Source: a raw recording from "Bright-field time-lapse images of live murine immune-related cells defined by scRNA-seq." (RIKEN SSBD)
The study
Single live mouse cells were filmed in bright field, then isolated by an automated cell picker and profiled by single-cell RNA sequencing, which gave each cell its type. One set covers three cell lines (T cell, leukemia, hematopoietic progenitor), apparently imaged as a mixture (inferred from the file name); another covers primary blood CD4+ T, CD8+ T and B cells.

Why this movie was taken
It is one of many recordings in a collection pairing each cell's live images with its sequencing-defined type; it was not chosen for any event. This cell was assigned to the hematopoietic progenitor line. Greyscale transmitted light, Nikon Ti2-E inverted microscope, 20x objective, one focal plane; no fluorescent marker, and brightness is optical contrast that depends on focus. 30 frames, 1 min apart, 0 to 29 min. The field is a 32 x 32 µm crop, enlarged 4x to 0.08 µm per pixel, with fixed contrast and no frames averaged or dropped. The crop appears re-centred on the cell in each frame (inferred), so travel across the dish cannot be read. No treatment or stimulus is recorded; medium, temperature and substrate are unknown.

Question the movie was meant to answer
What do the outline, shape and internal bright-field texture of this cell look like over 29 min, and do they change?

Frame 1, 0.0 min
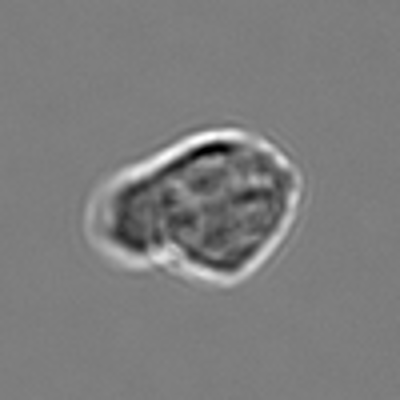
This is a single mouse hematopoietic progenitor-line cell, a type assigned by sequencing after filming. Such blood-forming cells typically carry a large nucleus in a modest rim of cytoplasm with mitochondria and vesicles. In related blood cells, an actin cortex under the membrane is tensioned by myosin II; where it contracts the cell narrows, and where actin polymerises or the cortex weakens the membrane pushes out. With no label or recorded stimulus, the movie probes unprompted behaviour: whether outline and internal texture hold steady or are remodelled over half an hour.

At the start the cell is polarised rather than rounded, about 17 by 12 µm, with a broad, granular body tapering into a narrower, smoother lobe. The body probably holds the nucleus, though no nuclear border can be traced and the mottling could equally be organelles or chromatin. An indentation on one flank separates body from lobe, suggesting local cortical contraction or a fold; the bright spot there could be ruffled membrane or attached material. The lobe could be a leading protrusion or a trailing uropod, which one frame of a re-centred crop cannot decide. The one-sided notch alone is weak evidence for division. The continuous, sharp edge and absence of obvious blebs suggest an intact cell.

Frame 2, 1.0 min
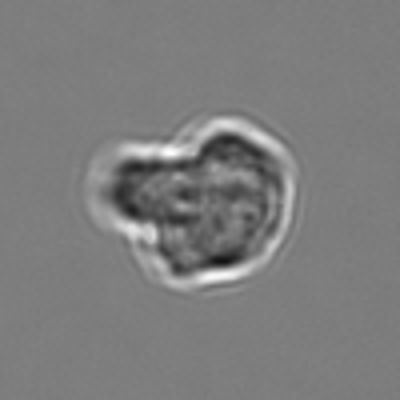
The cell is actively reshaping, and within one minute the constriction becomes two-sided. The flank opposite the first notch, smooth before, now steps inward where the body meets the lobe. The lobe has become a blunter cylinder about 7 µm wide, while the body bulges into a rounder mass, widening from roughly 12.5 to 13.5 µm. Overall length slips only slightly, to about 16.5 µm, and the projected area hardly changes, so the cell appears to redistribute its contents rather than simply extend. Myosin II probably tightens the cortex around the neck while pressure rounds the softer body. A roll that shows a different profile could contribute.

The two-sided waist makes division slightly less unlikely, but the notches are offset and the parts unequal, with no chromosome plate visible. The internal mottling is rearranged too, through cytoplasmic movement or a changed optical section. The lobe tip has a broad, soft margin, perhaps thin membrane or a tip out of focus, so front and rear remain undecided.

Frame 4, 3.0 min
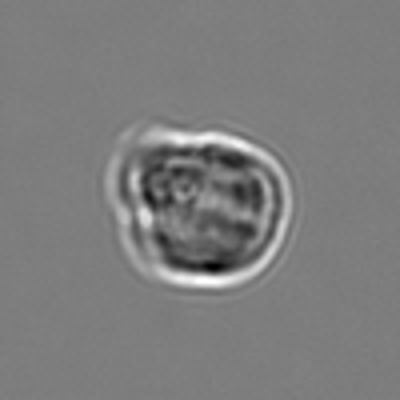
The cell withdraws its lobe and takes up a more compact form, so the waist was a passing state of the cortex. The lobe first narrows to a short cone while the body stays broad, and within the next minute merges into the body, shortening the cell from roughly 17 to 15 µm at nearly unchanged width. Myosin II probably drew in the lobe's cortex and pushed its contents back into the body as the neck relaxed, though a lobe tilting out of the focal plane would also look shorter. Losing the waist without separating argues against cytokinesis.

A thin, smooth, granule-poor margin now caps the former lobe side and reaches past the old notch, probably a membrane fold or thin sheet left by or replacing the lobe, although defocus widens such edges. Just inside, ring-like structures 1 to 2 µm across become visible, possibly vesicles carried back with the cytoplasm or newly in focus. Retraction would suit either a failed protrusion or a retracting rear.

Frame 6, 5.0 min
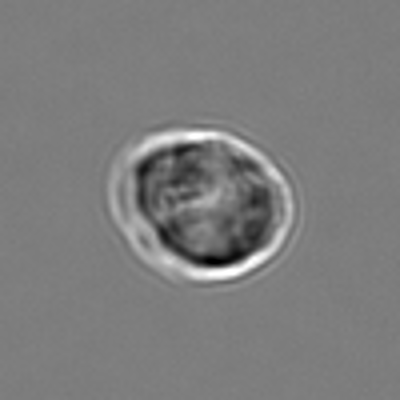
The cell keeps remodelling its former lobe side, which pushes out briefly and then settles, leaving a nearly smooth oval. At 4 min the thin margin there swells on one side of the old notch into a smooth, granule-free bulge about 2.5 µm deep, as a small indentation appears on the far flank. A minute later both are gone and the margin is a more even crescent, while length stays near 15 µm and width near 12 to 13 µm.

Clear cytoplasm beyond a sharp granular border could be a broad bleb, where pressure pushes out weakly held membrane before a new cortex draws it back, or an actin-rich sheet that excludes organelles. In other cells blebs can rise and retract in a minute or two, but the bulge's soft edge could also reflect tilt. The margin's persistence on one side makes a real polarised edge more likely than a passing defocus effect.

The ring-like structures are lost among short streaks, having moved or left focus.

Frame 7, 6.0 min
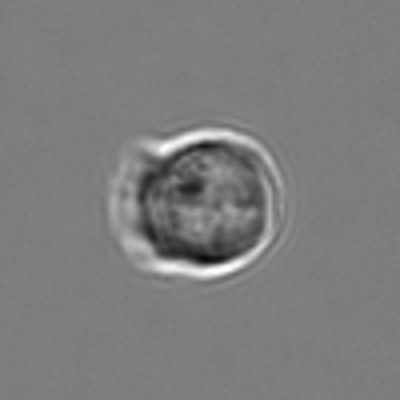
The cell spreads its granule-poor margin again on the former lobe side, so the smooth oval at 5 min was a pause rather than a resting shape. The margin is now a soft-edged cap about 2.5 to 3 µm deep and 10 µm across. A sharp notch marks where it flares from the body on one flank, with a shallower step on the other. The granular body has meanwhile rounded to about 11 to 12 µm, and total length has slipped to about 14 µm, so the cap appears partly as the body draws in behind it.

A broad, low-contrast cap with a flared corner fits a thin, actin-rich sheet or ruffle better than a round, pressure-driven bleb. Its return to the same side suggests a stable polarity, but does not show whether that side leads or trails. Tilt could still contribute: a faint double contour has appeared on the opposite edge. Inside, a dark patch about 2 µm wide replaces the streaks, perhaps a vesicle or organelle cluster entering focus.

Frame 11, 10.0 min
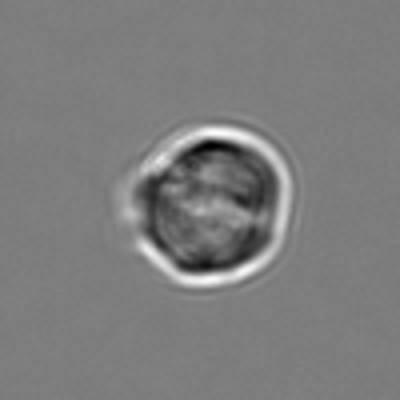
The cell gathers its broad cap into a point and then draws most of it in, becoming more compact while keeping the same polarity. At 7 min the cap tapers to a cone and the cell lengthens from about 14 to 15.5 µm, while the granular region behind it stretches from about 10 to 12.5 µm and sends a dark wedge toward the tip. Granular cytoplasm therefore moves into space the clear cap had opened a minute before. The cell then shortens steadily as the cone blunts and thins to a crescent, leaving by 10 min a faint patch about 2 µm deep and 5 µm wide. The body is now about 12 to 13 µm across, with straighter facets, perhaps where cortical tension varies.

Actin in the sheet probably disassembled while myosin II pulled the membrane back, although part of the cap may have tilted out of focus. A tapering, retracting end could be a uropod, a failed leading edge or an unstable ruffle.

At 8 and 9 min a round inner contour about 10 µm wide sits inside a clear rim, possibly the nucleus or the granular cytoplasm's edge. The far-side rim is lost by 10 min, so a focus effect remains possible.

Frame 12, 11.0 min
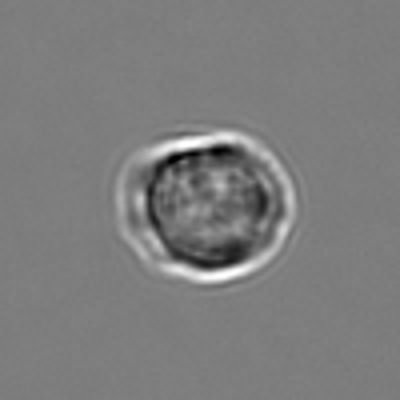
The cell pushes its granule-poor margin back out on the former lobe side, so the withdrawal up to 10 min was another partial cycle rather than a lasting return to a round shape. The faint patch becomes a clearly outlined crescent about 2 to 2.5 µm deep and 8 to 9 µm broad. The cell measures about 14 µm along this axis, while its width slips from about 13 to 12 µm. Renewed actin assembly probably spreads the sheet while the cortex narrows the flanks, although refocusing of a persistent fold could look similar.

A thinner clear rim, about 1.5 to 2 µm deep, also reappears on the opposite side. The cell is therefore still lopsided but not simply one-ended, and may have a shallow skirt around a thicker centre.

The round inner contour, again about 10 µm across, now encloses fine, even mottling instead of broad bands. Its return at a similar size favours a real compartment, either a large nucleus or the granular cytoplasm, without deciding between them.

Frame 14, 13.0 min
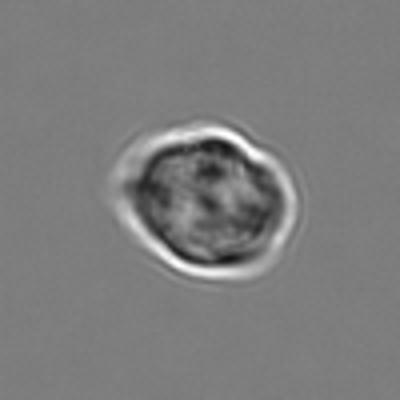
The cell keeps its clear crescent for a minute, then lets granular cytoplasm fill much of it and dents its flank near the opposite end. At 12 min the crescent is smooth and continuous, about 2.5 to 3 µm deep. By 13 min it is a faint, blunt-pointed cap, deeper on one side, with a dark wedge of granular material reaching into it. Overall length rises only from about 14 to 15 µm, so the cell mainly redistributes its contents. Local myosin II contraction at the dent could help push cytoplasm toward the cap, while actin there loosens, but a slight roll could produce both changes.

The clear rim at the far end is also lost as the granular region widens to about 11.5 µm and becomes angular. That weakens the nuclear reading of the round contour and favours a deformable granular cytoplasm edge. Fine mottling gives way to dark patches 1 to 2 µm across, perhaps regrouped organelles or a different optical section.

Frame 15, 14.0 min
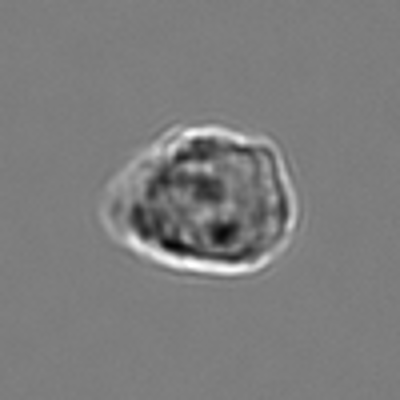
The cell extends its granule-poor cap again on the same side, so the filling at 13 min was brief. The cap is now a blunt cone about 3 to 4 µm deep and 9 to 10 µm across its base. The cell has lengthened from about 15 to 16 µm while narrowing by no more than about half a micrometre, with its projected area essentially unchanged. Renewed actin assembly at the cap could produce this, with at most mild flank contraction by myosin II. A small step with a doubled edge where the cap meets one flank suggests a thin sheet overlapping the thicker body, and a faint spot near the tip may be a small organelle or a fold.

The opposite end flattens into a facet, with a second contour 1.5 to 2 µm inside the membrane. This could be the nuclear edge, the granular cytoplasm's boundary or a membrane fold.

A compact dark body about 2 µm wide also appears near one flank, possibly a vesicle or organelle cluster. The sharper outline and finer texture suggest a changed optical section, so internal movement cannot be assumed.

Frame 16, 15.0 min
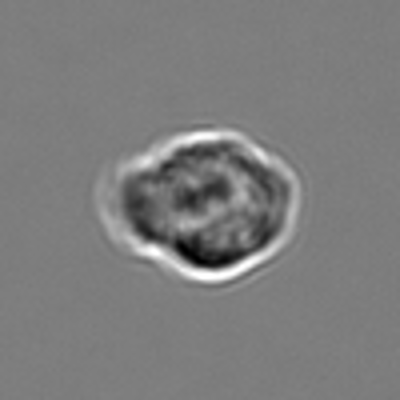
The cell fills its clear cone with granular cytoplasm and reshapes it into a blunt lobe, partly recreating the waisted form of the first minutes. The lobe is about 7 µm broad, with a smooth margin about 2 µm deep beyond the granules. Concave shoulders, deeper on one flank, set it off from the body, and the cell lengthens only slightly, from about 16 to 16.5 µm. Myosin II could be tightening the cortex at these shoulders and pushing cytoplasm into space the sheet had opened, but a roll could also expose a fuller profile.

As at 13 min, granules enter after the clear cap forms, which fits a protrusion being filled but does not establish which end leads.

The opposite facet bulges into a blunt angle beside a new shallow dent, so that end is remodelled too. A dark arc still lies 1.5 to 2 µm inside it, suggesting a real internal boundary or fold. The compact dark body is lost, while the central dark patch persists but looks two-part, perhaps through refocusing.

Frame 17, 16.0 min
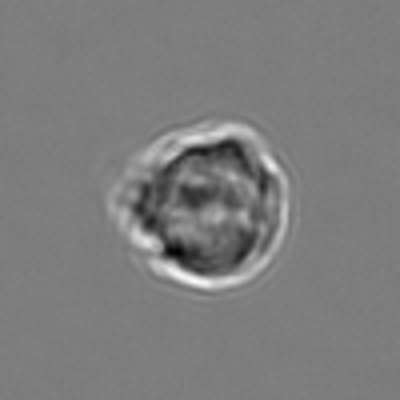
The cell pulls its filled lobe back within a minute, so the waisted form again proves short-lived. Length falls from about 16.5 to 14.5 µm while width rises from about 12.5 to 13.5 µm, as expected if cytoplasm returns to a body that rounds up. Myosin II contraction of the lobe cortex could drive this, although tilt would also shorten the profile.

The lobe is left as an uneven, crumpled cap with dark patches about 1 µm across at its base. One shoulder has deepened into a cleft where two edge segments look offset, suggesting slack membrane folding over the body as the lobe shrinks. On the other flank, the doubled edge fits a fold or thin sheet.

The opposite end rounds into a smooth arc with a clear rim 1.5 to 2 µm deep. The granular region inside is now about 8 to 9 by 10.5 µm, with an angular corner, so its boundary still looks deformable; whether it follows the nucleus remains unresolved. The central dark patch persists.

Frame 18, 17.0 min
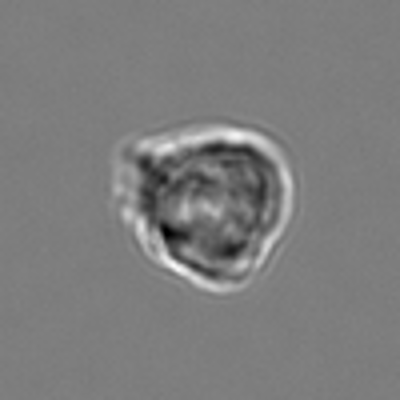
The cell smooths out its cleft and shifts its activity around the edge without changing size, so the retraction seen at 16 min has paused. Length and width hold near 14.5 and 13.5 µm. The offset edge segments now join into one oblique flank with a doubled contour, which supports the earlier reading of slack membrane folding over the body. A very dark spot persists just inside, perhaps the fold's base or an organelle cluster.

The crumpled cap becomes a blunt, ragged face, drawn into a corner on the other flank. Dark granular patches lie close behind its faint margin, about 2 µm deep, so the cortex there is probably still being reorganised rather than cleanly protruding.

A clear pocket about 2 µm deep also opens along the formerly clefted flank, toward the far end, beside a new shallow shoulder. It could be a small bleb or local spreading, though a slight roll could reveal it. The central dark patch breaks into finer arcs, so it was probably not a fixed structure in focus.

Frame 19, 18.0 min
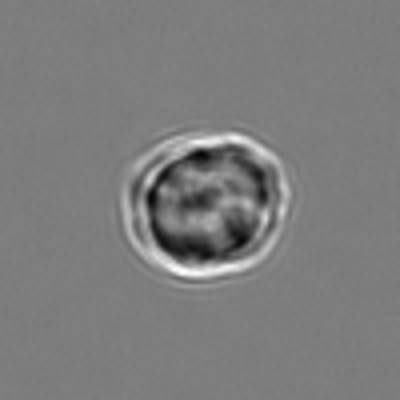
The cell resumes its retraction and rounds up, so the pause at 17 min was brief. The ragged face and its corner are drawn in, and the pocket near the far end has closed, leaving a nearly smooth oval. Length falls from about 14.5 to 13.5 µm and width from about 13.5 to 12 µm, which cuts the projected area by nearly a tenth. Because both shrink, the cell has probably grown taller rather than lost volume, as expected if myosin II tightens the cortex all round and thin sheets are withdrawn. Tilt or a focus shift could add to this.

A smooth, granule-poor crescent 1.5 to 2 µm deep persists on the former lobe side, with a thinner rim opposite, so some asymmetry survives the rounding.

The inner contour is again round, about 9.5 µm across, much as at 8, 9 and 11 min. That fits a nucleus, but also a deformable granular core that rounds with the cell. Fine arcs give way to coarse, blurred dark patches, including one near the centre, which suggests a changed optical section as much as organelle movement.

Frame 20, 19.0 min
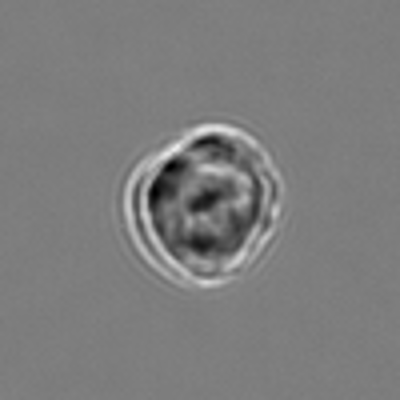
The cell stays contracted and shifts its bulge sideways: its projected area falls a few percent further, to the smallest of the movie so far, as its longer dimension swings across the usual lobe axis. It widens across that axis from about 12.5 to 13 µm and shortens along it from about 13.5 to 12.5 to 13 µm, so it is reshaped rather than spread. Granular cytoplasm pushes one flank into a blunt shoulder beside a flattened, slightly concave stretch, while the opposite flank tapers. Uneven cortical tension could direct contents toward softer flanks, although rolling or settling could change the profile similarly.

Smooth crescents about 1.5 to 2 µm deep remain at both ends, with doubled contours now extending along the tapered flank. They fit a thin skirt or membrane folds around a thicker core, leaving the cell less clearly one-ended.

The inner contour stretches with the body to about 9 by 11 µm, favouring a granular cytoplasm edge over a round nucleus. A curved line now inside it could instead be part of the nuclear border. The central dark patch sharpens, possibly a nucleolus or organelle cluster entering focus.

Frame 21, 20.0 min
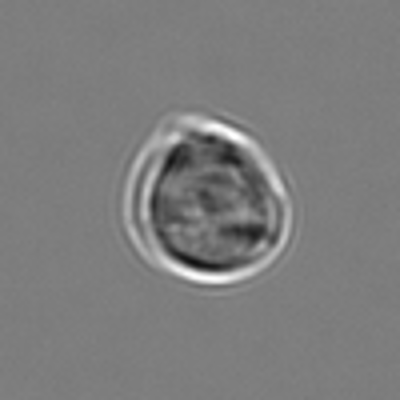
The cell spreads again from its most compact form, its projected area growing by about a tenth within the minute. The dented flank fills out, the tapered flank broadens into a smooth arc, and the outline becomes a rounded triangle about 13 to 14 µm across. Cytoplasm has probably flowed toward the flank that was narrow as cortical tension there eased, and the cell has probably flattened a little, while a straighter flank between bulge and far end may now be tauter. A slight roll or focus shift could give a similar profile.

The thin margin is remodelled too. At one end the clear crescent persists, about 1.5 µm deep, and now runs up to a faint corner over the former dent, as a thin sheet or fold would. At the other it shrinks to a short pocket, and the doubled contour along the tapered flank is lost, so that part of the skirt was probably drawn in or filled.

The central dark patch fades and breaks up, while an elongated one appears near the pocket, through organelle movement or a changed optical section. A faint remnant of the inner curved line persists, weakly supporting a real boundary, possibly nuclear.

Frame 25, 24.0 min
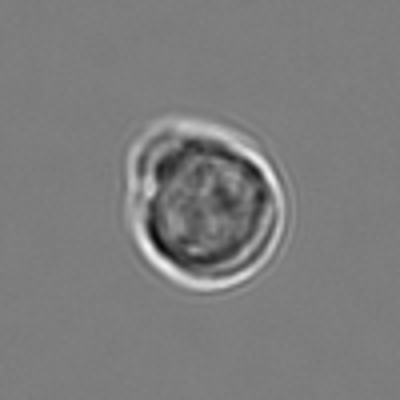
The cell rounds, roughens and smooths again within four minutes, so cortical activity continues without rebuilding the long lobe. At 21 min it is a smooth oval with clear rims at both ends. By 22 min one flank comes to a blunt point, and at 23 min the outline turns angular, with bumps about 1 µm high and a step in the former lobe side's margin, as its projected area swells by roughly 6%. Uneven myosin II tension probably let cytoplasm push out at softer spots, as small blebs or blunt protrusions. By 24 min they are mostly absorbed and the area falls back, while the lobe-side crescent is confined to a bulge about 2 µm deep beside a pinch, and a thin rim spans the opposite side.

A dark band crosses the granular core at 23 min but is gone a minute later; this favours organelles or a fold over a chromosome plate.

At 24 min a round contour about 8.5 µm across encloses fine mottling, with darker cytoplasm outside part of it. It could be a nuclear border or simply the edge of a granular core that has rounded, since one focal plane shows no continuous envelope.

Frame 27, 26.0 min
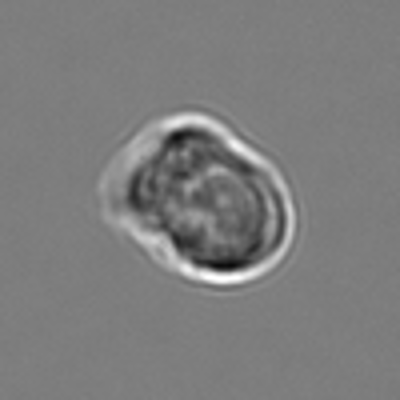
The cell rebuilds its protrusion on the former lobe side, so the rounded spell from about 18 min did not erase its polarity. At 25 min granular cytoplasm noses toward the clear bulge and the pinch beside it deepens into a notch, while the outline turns angular and most of the lengthening takes place. By 26 min the bulge has spread into a soft-edged cap about 2.5 to 3 µm deep, and the cell has lengthened along its lobe axis from about 13 to 15.5 µm. Actin assembly could spread the cap while myosin II dents the flanks, one now concave and the other crumpled, with a small loop that suggests folded membrane. Tilt could contribute.

Coarse granules now crowd the lobe half, while a finer, more even area with a curved border, about 5 to 6 by 7 µm, lies toward the far end. A nucleus set away from the lobe could look like this. However, the round 8.5 µm contour of 24 min was gone by 25 min and the new border is smaller, so the two need not be the same structure.

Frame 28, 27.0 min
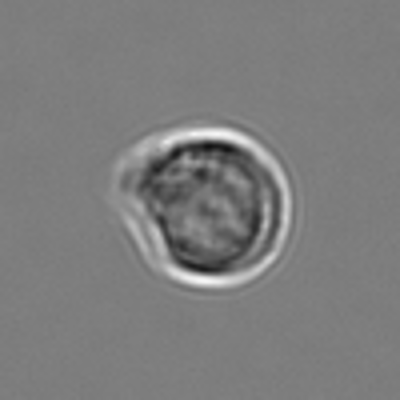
The cell draws its cap in again and rounds its body, so the protrusion rebuilt by 26 min lasts only a minute or two. Length falls from about 15.5 to 14.5 µm as the concave flank fills into a smooth arc and the broad cap shrinks to a blunt corner about 2.5 µm deep, still on the former lobe side. Myosin II probably retracts the sheet as tension at the concave flank eases and cytoplasm returns to the body, though tilt could also hide part of the cap.

The notch and loop on the other flank become a straight, doubled margin about 1.5 to 2 µm wide, running up to the corner. This fits folded membrane pulled taut into a thin skirt. A small dark patch in the corner may be a trapped organelle or a fold.

The granular core is now nearly round, about 9 by 10 µm, and the finer area's curved border is lost in patchy mottling, so the nuclear position suggested at 26 min is not confirmed. The clear rim and inner contour at the far end persist from 26 min, which fits a thin skirt or the core's edge but could also come from focus.

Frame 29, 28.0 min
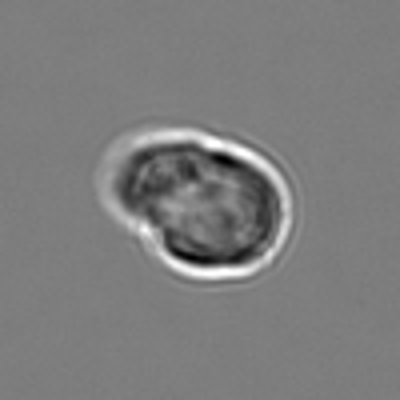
The cell drives granular cytoplasm back into its former lobe side, rebuilding the filled, waisted form seen near the start and at 15 min, so the retraction at 27 min was a brief interruption. Length rises from about 14.5 to 16 µm while width falls from about 13 to 11.5 µm. A broad lobe, about 8 µm across, replaces the blunt corner, with only 1.5 to 2 µm of granule-poor margin beyond the granules. Myosin II probably squeezes the flanks and pushes cytoplasm into a softer cortex, though a roll could contribute.

The doubled skirt on one flank collapses into a sharp notch, as a membrane fold would if drawn inward, and a shallower step forms opposite. The notches are offset and mottled cytoplasm continues between them, so cytokinesis remains unlikely.

At the far end, the clear rim and inner contour are largely lost as granular material reaches the membrane. That contour was probably a shifting cytoplasmic edge or a focus-dependent fold rather than a fixed structure.

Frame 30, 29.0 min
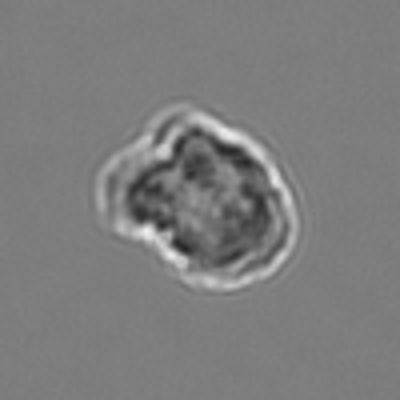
The cell crumples its edge and pushes out a new shoulder on one flank, so the movie ends in remodelling rather than rest. Length holds near 16 µm while width rises from about 11.5 to 13.5 µm. Myosin II probably pulls in both flanks unevenly while granular cytoplasm pushes into a softer stretch beside the lobe; a roll could contribute.

The granular lobe narrows to about 5 to 6 µm between two clefts, but a thin outer contour bridges the cleft beside the new shoulder. That fits a membrane fold or sheet over a notched core better than a cleavage furrow. Layered clear margins 2 to 2.5 µm deep now cover the lobe and return at the far end, so that skirt recurs, whether through spreading or focus.

Dark patches sharpen without revealing a nucleus. Over 29 min the cell changes outline and texture repeatedly, usually rebuilding its lobe on the same side, without visible division or breakdown; which end leads remains unresolved.

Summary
This hematopoietic progenitor-line cell continually remodels its surface. Cultured human CD34+ progenitors likewise polarise, with actin at a leading edge and a uropod behind (PMC2794375), and mouse neutrophils need RhoA and myosin contraction to retract the uropod (PMC3808352). Actin assembly spreading the membrane and myosin II tension driving cytoplasm into softer regions probably apply here, but nothing is labelled. The cell begins polarised, about 17 by 12 µm, with a lobe that forms a waist at 1 min and is withdrawn by 3 min. A clear, granule-poor margin then advances and retracts on the same side: it spreads at 6 min, sharpens to a cone at 7 min, shrinks to a faint patch by 10 min, and returns at 11 to 12 and 14 min. Granular cytoplasm fills it at 15 min, and the lobe crumples back at 16 min. The cell stays mostly compact, about 12 to 14.5 µm across, from 18 to 24 min. Its projected area is smallest at 19 min and recovers by about a tenth a minute later. It rebuilds the cap at 25 to 26 min, retracts it at 27 min, and ends lobed and notched at 28 to 29 min, about 16 µm long. I saw no division or breakdown.

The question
The movie answers the outline part clearly and the texture part only partly. The outline is continuous but changes almost every minute, between a lobed, waisted form (0, 1, 15, 28 and 29 min), a capped form (6, 14 and 26 min) and compact forms (10 and 18 to 20 min). The longest dimension ranges from about 13 to 17 µm, and the lobe usually returns to the same side. Internally, a mottled granular core sits inside a variable clear margin, with shifting patches, arcs and rings. This texture changes too, but one focal plane cannot separate organelle movement from rolling or refocusing. No nuclear border could be established, and migration cannot be read from a re-centred crop.

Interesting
1. The protrusion recurs on one side, even after the compact spell at 18 to 24 min. Two other cells of this line, one from the same plate, are also restless in outline but show no clear margin held on one side, so a shared optical bias is an unlikely cause. This could mean a lasting polarity axis, as a leading edge or a uropod. I am fairly confident of the recurrence, but not of which end leads. Uncropped tracking with actin and myosin II reporters would test it.

2. Clear membrane sometimes advances first and granules follow within a minute. This is clearest at 6 to 7 and 12 to 13 min, when the granular region lengthens by about 2 µm as the clear margin thins, and weaker at 14 to 15 min. It could be a sheet or bleb later filled by pressure-driven flow. My confidence is low to moderate, with few cases and coarse sampling: blebs in other cells expand within 10 to 30 s and retract in 1 to 2 min (PMC4632591), so whole events could fall between frames. Imaging every few seconds with membrane, actin and organelle labels, with and without Arp2/3 or myosin II inhibition, would separate these.

3. A smooth outer contour often lies outside the granular core, and at 29 min it bridges a cleft. It could be a thin skirt or folded membrane reserve that buffers the shape changes. The same two comparison cells mostly show a single sharp edge, so the doubling belongs to this cell's shape, tilt or height. My confidence is moderate, because tilt or defocus can double edges. Three-dimensional imaging of labelled membrane, with volume measured, would test it.

